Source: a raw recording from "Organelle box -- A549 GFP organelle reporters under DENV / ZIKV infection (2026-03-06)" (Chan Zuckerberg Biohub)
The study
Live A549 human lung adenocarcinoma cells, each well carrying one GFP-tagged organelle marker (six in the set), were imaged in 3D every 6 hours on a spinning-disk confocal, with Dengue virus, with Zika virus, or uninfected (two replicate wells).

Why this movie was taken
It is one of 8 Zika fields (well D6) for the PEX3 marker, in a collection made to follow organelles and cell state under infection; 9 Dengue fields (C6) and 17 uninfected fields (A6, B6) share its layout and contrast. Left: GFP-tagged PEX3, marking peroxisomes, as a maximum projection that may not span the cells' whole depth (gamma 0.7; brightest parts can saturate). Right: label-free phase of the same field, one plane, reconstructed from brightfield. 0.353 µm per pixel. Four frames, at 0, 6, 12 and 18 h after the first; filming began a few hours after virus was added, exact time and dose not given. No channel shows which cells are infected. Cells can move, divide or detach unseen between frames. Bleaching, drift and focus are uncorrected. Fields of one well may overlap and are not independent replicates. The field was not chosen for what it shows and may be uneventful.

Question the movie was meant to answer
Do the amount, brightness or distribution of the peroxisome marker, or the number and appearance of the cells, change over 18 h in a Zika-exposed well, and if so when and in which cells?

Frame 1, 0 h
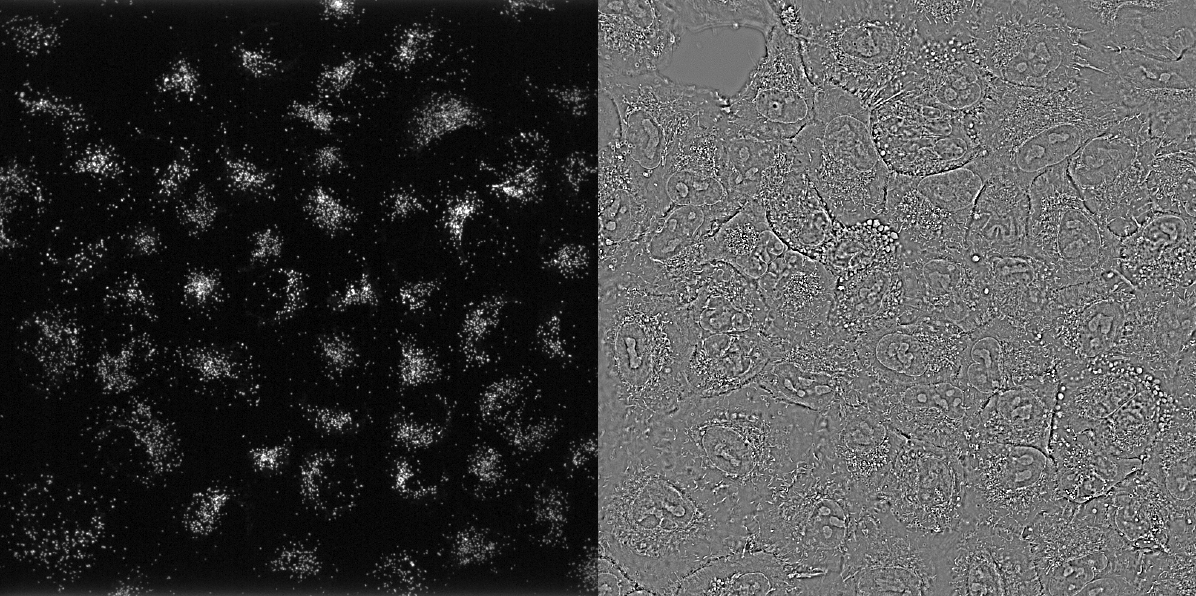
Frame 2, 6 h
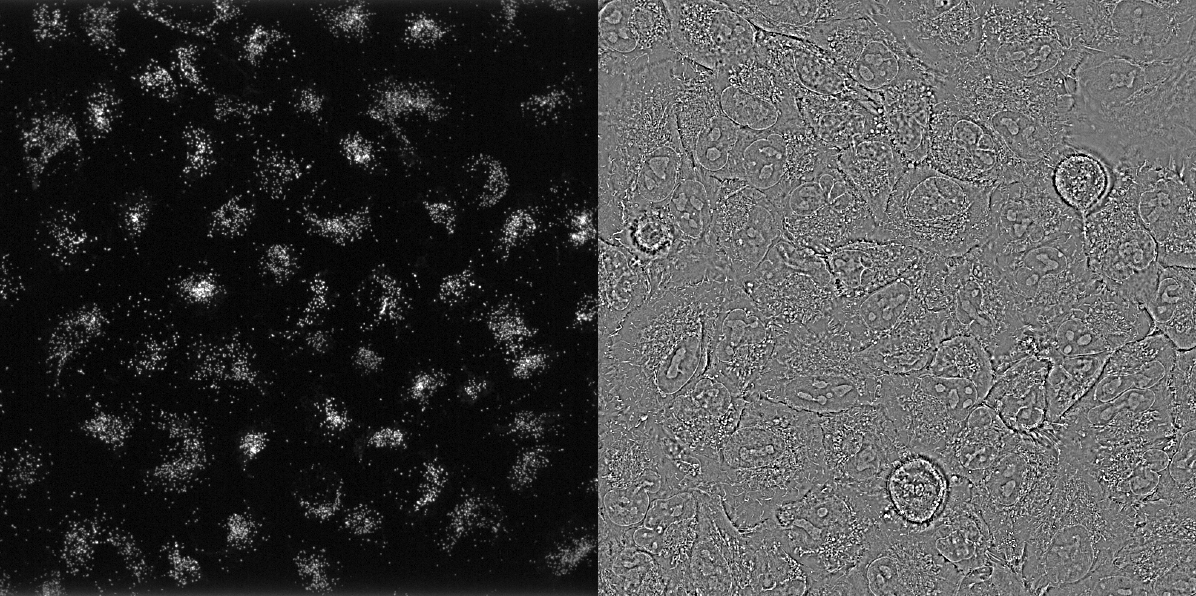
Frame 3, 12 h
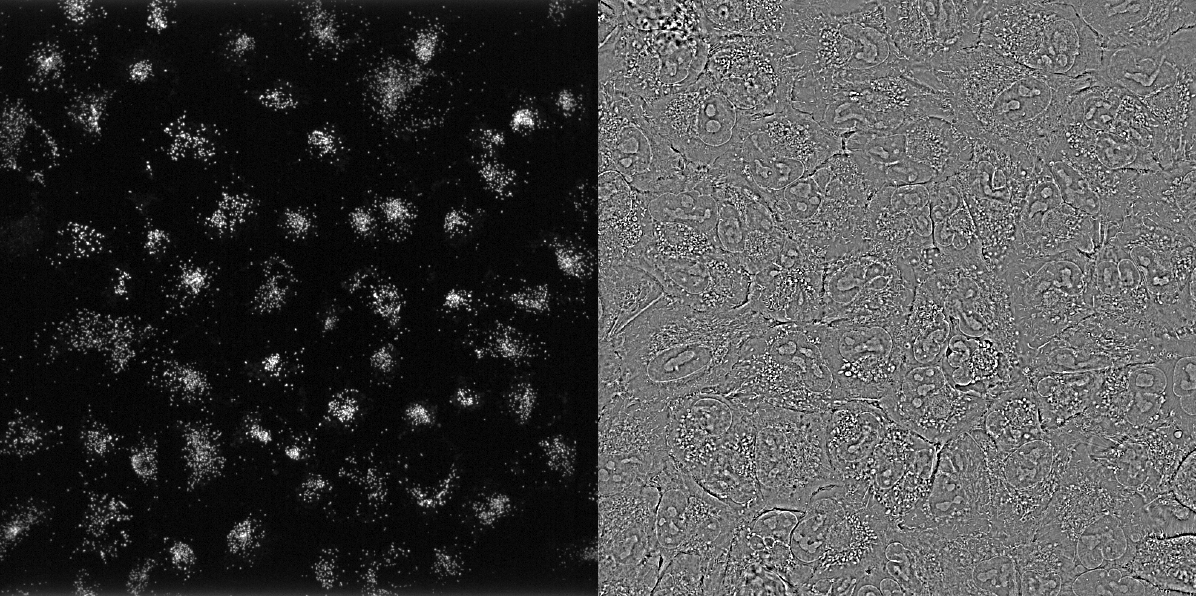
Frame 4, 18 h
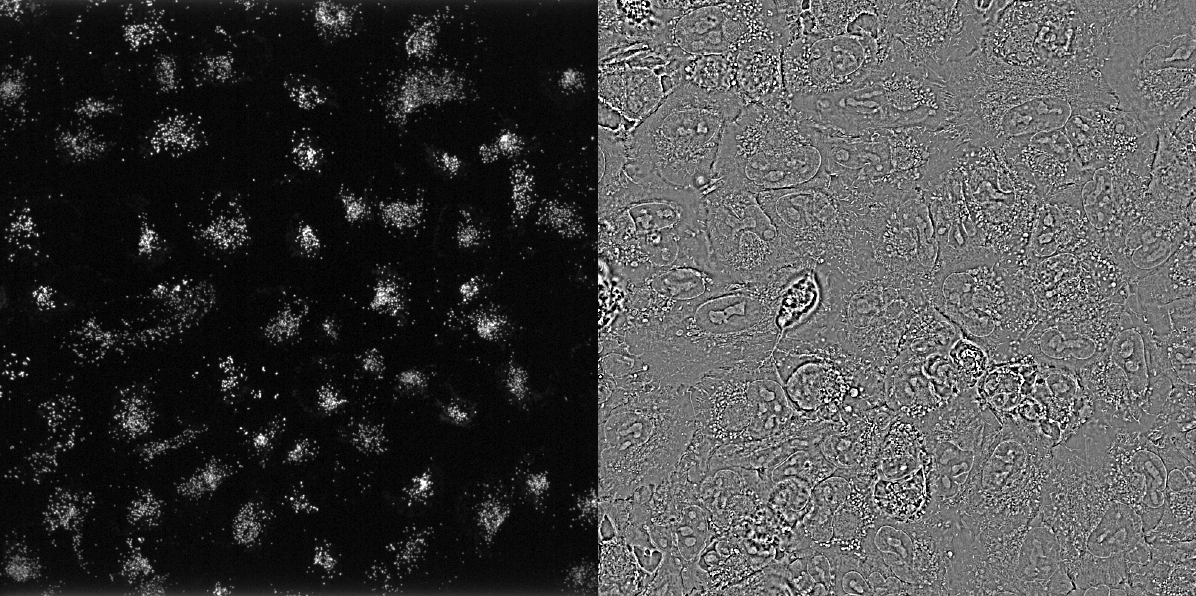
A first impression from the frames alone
Vacuolation and rounding appear in contiguous neighbours while most of the sheet stays flat. At 18 h adjacent cells are rounded or filled with large vacuole-like compartments, beside granular clumps and vesicle-crammed cells. Earlier frames show only one retracting cell and an edge clump. Per the notes, strongly textured area rises from 1-2% to about 7%. The clustering suggests a local cause: virus spreading from a first infected cell, a wave of death signals, or one clone with shared sensitivity. Zika-induced ER vacuoles are known from other work, but no channel here identifies infected cells, and the uninfected fields began sparser.

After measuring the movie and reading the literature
Some Zika-exposed cells look hollowed out by 18 hours
By the last frame, clear compartments and shrunken cells appear in all three Zika-exposed fields examined and in neither of two sparser uninfected fields, probably ordinary Zika damage, but infection was not marked and spread between neighbours was not shown.

Tests needed to name the cause are missing: no viral antigen, ER marker, density-matched control, second Zika well or closely spaced frames. The neighbour-clustering test was run and is inconclusive.

What is seen is a real late change. At 18 h a chain of about four touching A549 cells has contracted or holds dark-edged clear compartments, with a spindle, a rounded cell and a vesicle-crammed pair nearby; by hand score 6 of 59 positions are strictly affected and 16 of 59 loosely. Coarse texture rises from 0.3-2% to 8% of the area, partly because round cells, clumps and a general contrast rise are counted. The event is not confined to one contiguous group: clumps or compartments also appear at the top, left edge and bottom-left.

The six strict cells lie close together (p=0.0006), but were chosen from the group already named. All sixteen give 24.5 µm, inside the central 95% of random labels (one-sided p=0.038). Clustering is not established.

Clear-compartment cells at 18 h appear in 3 of 3 Zika fields, 0 of 2 uninfected and 0 of 1 Dengue, scored by eye. About 3 of 4 cells in the pairs of ZIKV_6 and ZIKV_0 looked flat at 12 h; one was already granular. Several results go against a virus-specific reading. The controls were sparser. Rounded or retracted neighbours occur in uninfected fields and in Dengue at 0 h. Texture in ZIKV_0 at 18 h (0.78%) is below Dengue (1.68%) and below an uninfected field at 12 h (1.64%). All Zika fields share one well.

The likeliest explanation, at about 60%, is ordinary Zika cytopathic effect in a minority of cells; infection, ER origin and death are inferred. Crowding or a well effect stays at about 25%. The phase image is one plane, so some compartments may be gaps; projection affects the peroxisome channel, where no clear per-cell difference was found, but cannot create the phase change. A wave from one first cell is unlikely in view of the separate foci, but 6 h spacing cannot order events.

The nearest paper opened, PMC6971992, describes ER-derived vacuoles and paraptosis-like death under Zika; PMC9431523 reports rounding of Zika-infected A549 from about 24 h. No paper comes with the record. Nothing new is established; only whether vacuolated cells adjoin more than chance remains open.

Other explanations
1. Crowding after confluence, cell extrusion, or an effect of well D6, about 25%. For: the two strongest fields (ZIKV_7, ZIKV_6) were nearly full from 0 h; controls never matched them. Against: DENV_3 closed like ZIKV_0 without clear-compartment cells (1 field each). Not excluded.
2. Artefact as the whole explanation, about 10%: floating clumps, focus or reconstruction contrast, spaces between retracted cells read as vacuoles. For: clumps overlie cells and contrast drifts. The phase is one plane, so a compartment cannot be told from a gap above or beside a cell by depth. Against: closed outlines around in-focus cores in 3 of 3 Zika fields. GFP maximum projection could stack peroxisomes from overlying cells, which weakens the null PEX3 result but does not create the phase change.
3. Spread from one first cell or a death-signal wave, about 10% for this field. For: one retracting cell near the later chain at 12 h. Against: several foci in the field at 18 h and late onset in 3 fields at the same frame. Cannot be ordered at 6 h spacing.
4. Sister cells or a sensitive clone as the reason for adjacency, about 15%: 2 pairs and 1 chain fit; no lineage available.
Rivals 3 and 4 concern adjacency and may coexist with the main explanation, so values need not sum to 1.

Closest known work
Nearest: PMC6971992 (opened, passages), a review describing ER-derived vacuoles and paraptosis-like death in Zika-infected cells by time-lapse and electron microscopy, citing Monel et al. 2017 (not opened). Same: large vacuoles in cells given Zika. Differs: infection and ER origin are stated there; untested here.
PMC9431523 (opened, passages): A549 given Zika at MOI 1; impedance falls from about 24 h with more rounding, detachment complete about 60 h. Same cell line and broadly compatible timing; no vacuoles or clustering in passages read.
PMC10754076 (opened, passages): Zika perinuclear ER-rich replication compartments rising from 16 h; not large clear vacuoles.
PMC13288479 (opened, passages): asymmetric replication vesicles and unfolded protein response in Zika-infected A549; search for vacuoles returned no passage.
PMC6678468 (opened, passages): Zika lowers peroxisome number in U251 at 48 h; not seen per cell here, but time, cell and measure differ.
PMC9555206, PMC7697661 (abstracts only): Zika-linked vacuoles in neural progenitors. PMC7150866 (abstract only): bystander apoptosis with La Crosse virus.
Left as new: nothing established. Adjacency of vacuolated cells is the only open point.

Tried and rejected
Fine-texture SD flagged 37-49% of ZIKV_7 at every frame at SD>40 and was not selective; the coarser band finds the visible ZIKV_7 and ZIKV_6 cells but outlines the ZIKV_0 pair only partly, so low values are not proof of absence. GFP registration was weak (peaks 0.11-0.41), so no cell was tracked automatically. PEX3 loss in affected cells was not seen, with a measure not shown able to find a known loss. Juxtanuclear granule zones were considered as an infection sign and dropped: peroxisomes cluster beside the nucleus in an uninfected field too, and indented nuclei occur at 0 h. Not opened: ZIKV_8, uninfected1_7, uninfected2_6, DENV_8 (limit of five movies). No tool call remained for blinded rescoring or clustering tests in the other fields.

